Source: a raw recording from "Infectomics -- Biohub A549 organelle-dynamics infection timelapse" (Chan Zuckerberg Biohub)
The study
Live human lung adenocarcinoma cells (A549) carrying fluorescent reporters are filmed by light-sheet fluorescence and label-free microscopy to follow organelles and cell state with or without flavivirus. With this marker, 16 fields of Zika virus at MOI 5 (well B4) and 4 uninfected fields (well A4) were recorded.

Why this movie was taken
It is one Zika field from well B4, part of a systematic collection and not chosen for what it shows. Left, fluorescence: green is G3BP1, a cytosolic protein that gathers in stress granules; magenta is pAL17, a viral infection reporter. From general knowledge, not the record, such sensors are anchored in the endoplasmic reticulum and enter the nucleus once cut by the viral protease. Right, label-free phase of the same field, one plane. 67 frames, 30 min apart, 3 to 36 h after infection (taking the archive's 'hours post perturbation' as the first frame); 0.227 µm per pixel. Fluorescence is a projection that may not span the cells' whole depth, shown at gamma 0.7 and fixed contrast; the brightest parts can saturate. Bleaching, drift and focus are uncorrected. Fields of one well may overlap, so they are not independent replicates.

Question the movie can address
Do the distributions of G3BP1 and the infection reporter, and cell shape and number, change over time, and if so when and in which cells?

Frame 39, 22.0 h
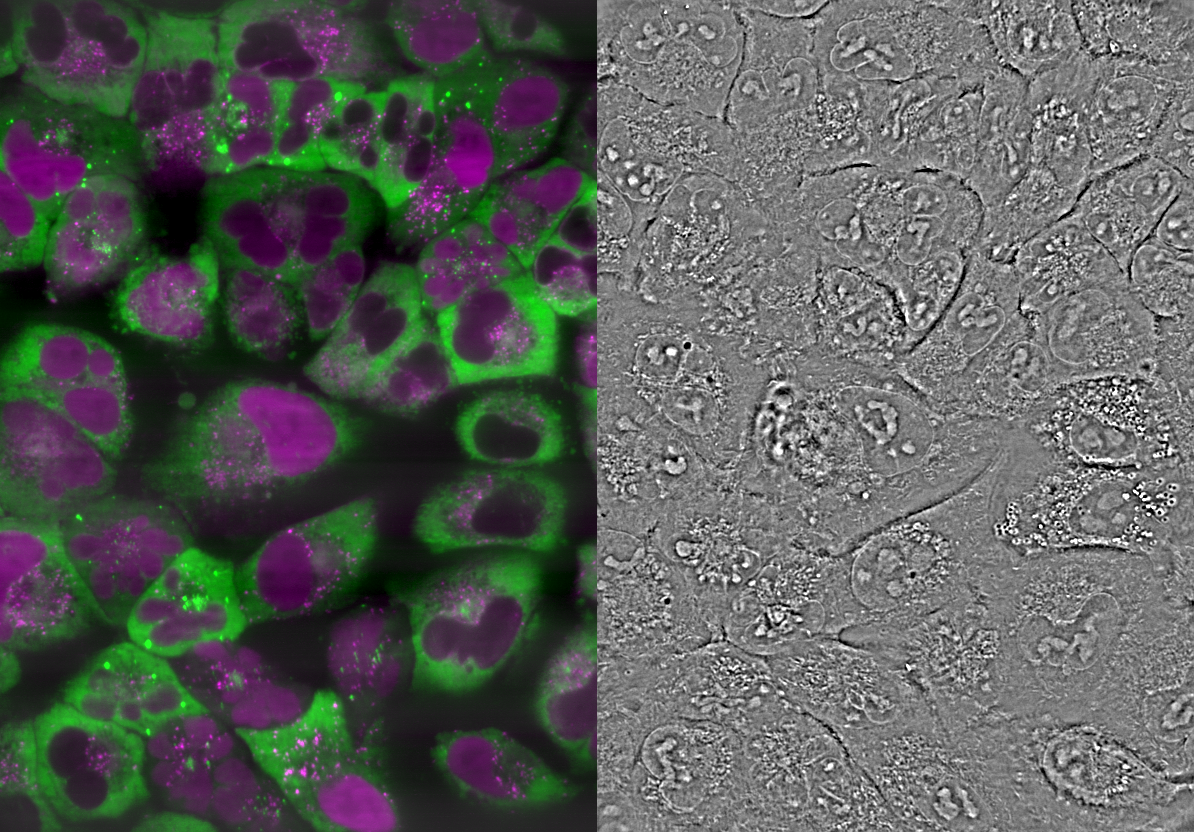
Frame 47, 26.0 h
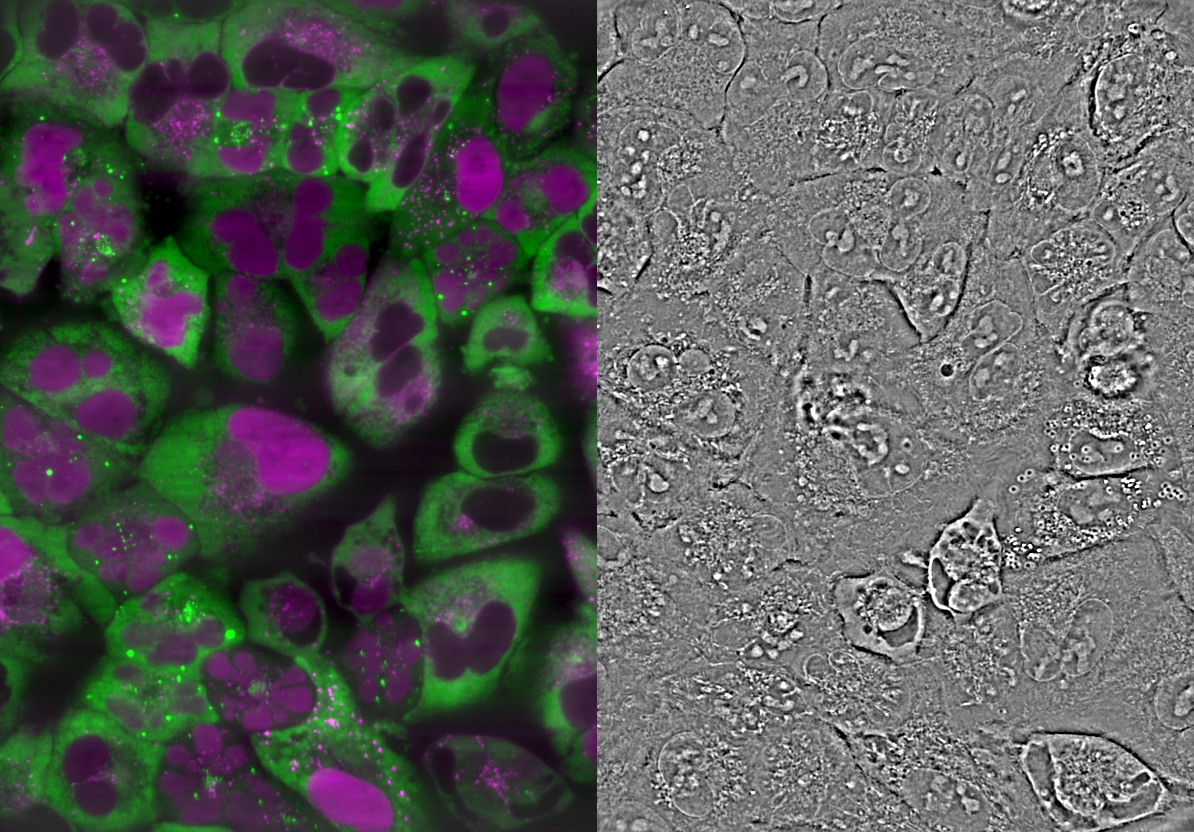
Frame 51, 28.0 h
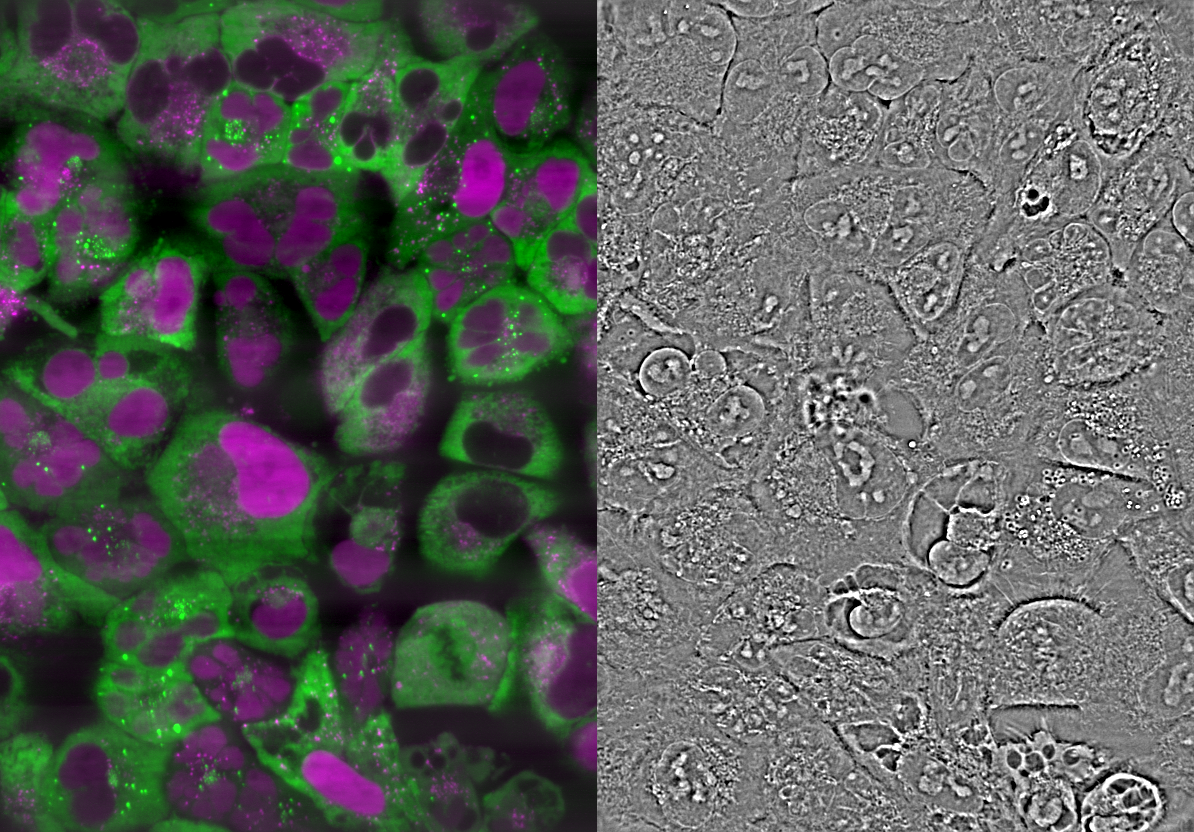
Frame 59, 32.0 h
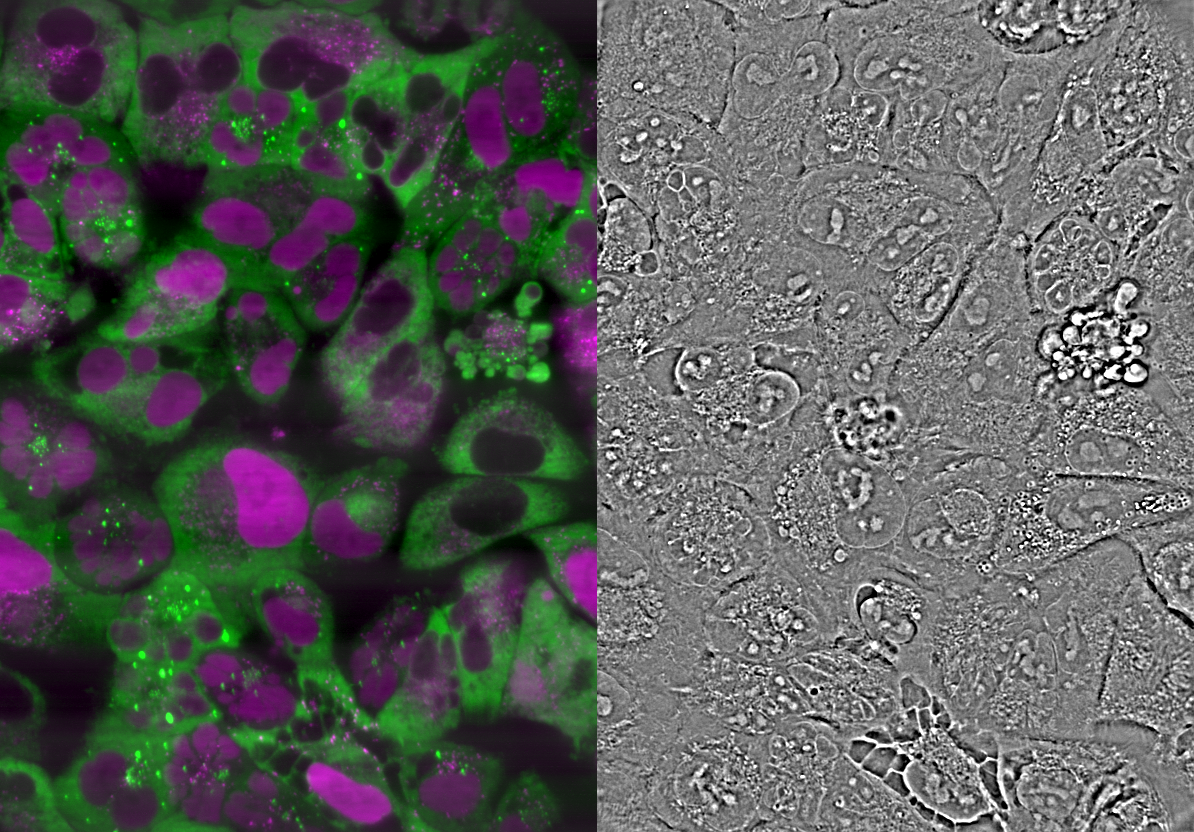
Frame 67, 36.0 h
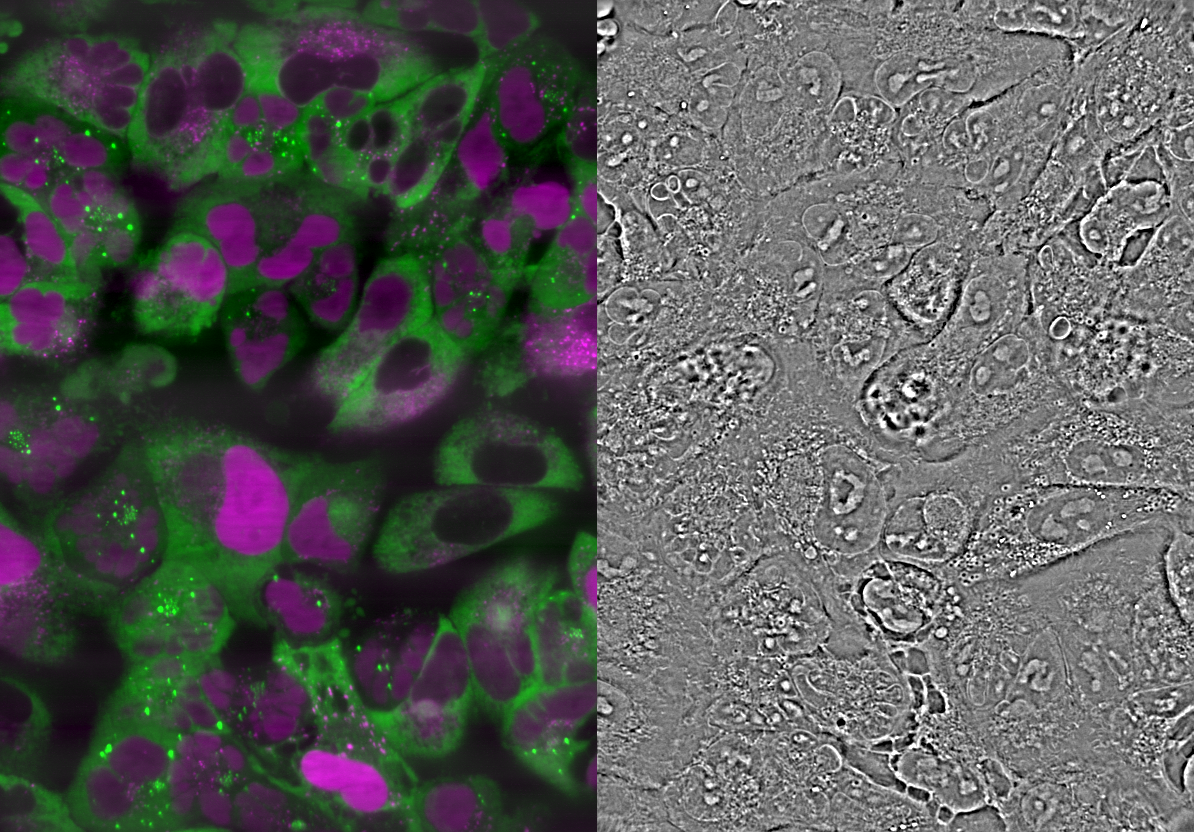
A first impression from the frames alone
A rounded, G3BP1-poor juxtanuclear zone forms beside the brightest reporter nucleus, a candidate viral replication compartment. Seen: at 18-20 h the area beside this nucleus holds scattered reporter puncta and mixed signal. From about 22-24 h it becomes a rounded zone poor in G3BP1, with faint even reporter haze. G3BP1-rich cytoplasm surrounds it and the flattened or concave face of the nucleus borders it. The zone lasts to 36 h while the puncta thin out and nuclear reporter keeps rising. Established: Zika remodels ER into perinuclear replication compartments and rearranges microtubules and intermediate filaments around them, and membrane-packed areas leave less room for cytosolic proteins. Inference: the zone could be that compartment, so G3BP1 exclusion would mark the factory without a viral label. It might also help explain why this cell has few G3BP1 foci, if viral RNA is sequestered there. The notes track the nucleus but not this zone. An ordinary Golgi-centrosome region is the main alternative.

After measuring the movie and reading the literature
Rounded patch beside nucleus, possibly Zika's known factory
Late in a Zika movie, one infected lung cell holds a smooth rounded patch low in the protein G3BP1 beside its nucleus; it resembles the known viral factory, but low G3BP1 does not identify it, because 7 of 7 measured patches in uninfected cells were also low and 5 of 11 measured patches in the infected well were high.

What the claim needs, viral RNA or protein plus ER, Golgi and centrosome labels, cannot be had from these movies. The test that could be run, whether low G3BP1 is special to infection, came out against: 7 of 7 hand-picked juxtanuclear regions in two uninfected fields were G3BP1-poor (0.18-0.85), a third uninfected field looks alike, and an automated index did not separate the conditions.

Seen: in the large central cell, the area in the nuclear concavity is clearly G3BP1-poor late, at 0.42-0.57 of far cytoplasm from 28.5 to 34.5 h and 0.68 at 36 h. Reporter haze stays there while puncta fade and move to the rim, and phase shows a fine-grained patch edged by vesicles. Less certain: its start. Against far cytoplasm the depletion begins at 24 h; against cytoplasm at equal distance from the nucleus it begins only at 28.5 h, and that ratio was already low at 18-19.5 h, when segmentation is poor. So new formation is not shown, and some of the fall is the outer cytoplasm brightening.

Inferred: this is the known Zika replication compartment (about 60%). The nearest paper opened, PMC8699624, describes a single ER-derived body beside a bean-shaped nucleus; PMC13288479 describes asymmetric clusters in A549. Ten of 11 zones picked in Zika fields lie beside reporter-positive nuclei, and 9 of 11 were smooth in green against 0 of 7 uninfected regions. These picks were not blinded, come from one well, and reporter excess itself was present in 7 of 7 uninfected regions and missing in 3 of 11 Zika zones.

G3BP1 cannot be the marker. Of the 11 zones, 6 were poor (0.36-0.74) and 5 rich (1.42-3.37), among them the cell beside the target; one rich zone sits by a nucleus without clear reporter. Published work also differs in sign: G3BP1 with Zika dsRNA (PMC6613768), but excluded from SARS-CoV-2 organelles (PMC10830107). Mixed sign may reflect compartment state or thin, vacuolated cytoplasm; cause is untested, as is the idea that sequestered RNA explains few foci.

Could processing create it? A partial-depth projection or thickness could lower green locally, and nuclear glare could add haze; the phase patch and rim puncta argue against this as the whole cause (about 15%). Saturation is excluded for sampled late frames.

The record has no paper. What is left as new is small: live G3BP1 sign in 11 candidate zones. A blinded count with dsRNA, ER and Golgi stains would decide.

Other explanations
(1) Ordinary Golgi-centrosome-ER region, better seen as the cell spreads: about 25%. For: 7 of 7 uninfected regions are as G3BP1-poor and reporter-rich; the automated annulus minimum has medians of 0.29-0.42 in Zika and 0.30-0.41 in uninfected fields, and the target zone at 0.47 is not extreme; the target's equal-distance ratio was already low at 18-19.5 h. Against: uninfected regions granular in 7 of 7; phase border in the target. (2) Aggresome-like vimentin-caged body: reported as part of the same asymmetric compartment in infected A549 (PMC13288479), not separable here. (3) Optical cause (cell thickness, partial-depth projection, nuclear glare): about 15% as main cause. The projection could make a zone look poor where the cell is thin or out of the projected range, and nuclear glare could add haze. Against: the one-plane phase image shows a patch in the same place, puncta sit on its rim, and a neighbouring zone has the opposite green sign in the same frame. There is no z-stack to settle it.

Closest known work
Nearest: PMC8699624 (opened, passages): Zika condenses ER into one compartment beside a typically concave, bean-like nucleus; mature in 79% of infected SNB19 cells at 24 h, dsRNA inside. Same place, shape and approximate time; differs in cell line and in using ER and viral stains; passages read do not cover G3BP1. PMC13288479 (opened, passages): asymmetric centrosomal vesicle clusters in Zika-infected A549, fixed. PMC10754076 (opened, passages): live merging of ER clusters into perinuclear compartments, with 'perinuclear similar regions' as the uninfected comparison. PMC13517270 (opened, passages): NS3 alone makes a similar body. PMC6613768 (opened, passages): G3BP1 colocalises with dsRNA in Zika infection, contrary to exclusion. PMC10830107 (opened, passages): G3BP1 excluded from SARS-CoV-2 replication organelles. PMC9640912 (opened, passages): similar ER-anchored reporter; perinuclear ER signal rises in dengue. PMC5915449 (abstract only): perinuclear Zika factory in Vero. Left as new: only the live G3BP1 sign of candidate compartments, mixed in 11 cells.

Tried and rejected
Automated green minimum around each nucleus (five fields, five times) does not separate Zika from uninfected; some sectors hit gaps or neighbours, though it found the target zone. Its correlation with nuclear reporter changes sign among fields. Edge slope does not discriminate (0.42-0.83 per µm Zika, 0.34-0.89 uninfected), so sharpness rests on the eye. Nuclear segmentation before about 20 h is unstable. Several control crops in a check missed their region and were replaced or unused; control disks may include nuclear edge. Not run: blinded or exhaustive zone count, zone area over time, G3BP1 sign against foci number. All frames were available and the target was sampled every third frame, so excerpting is not the cause; medians over sectors hide variation inside the zone.

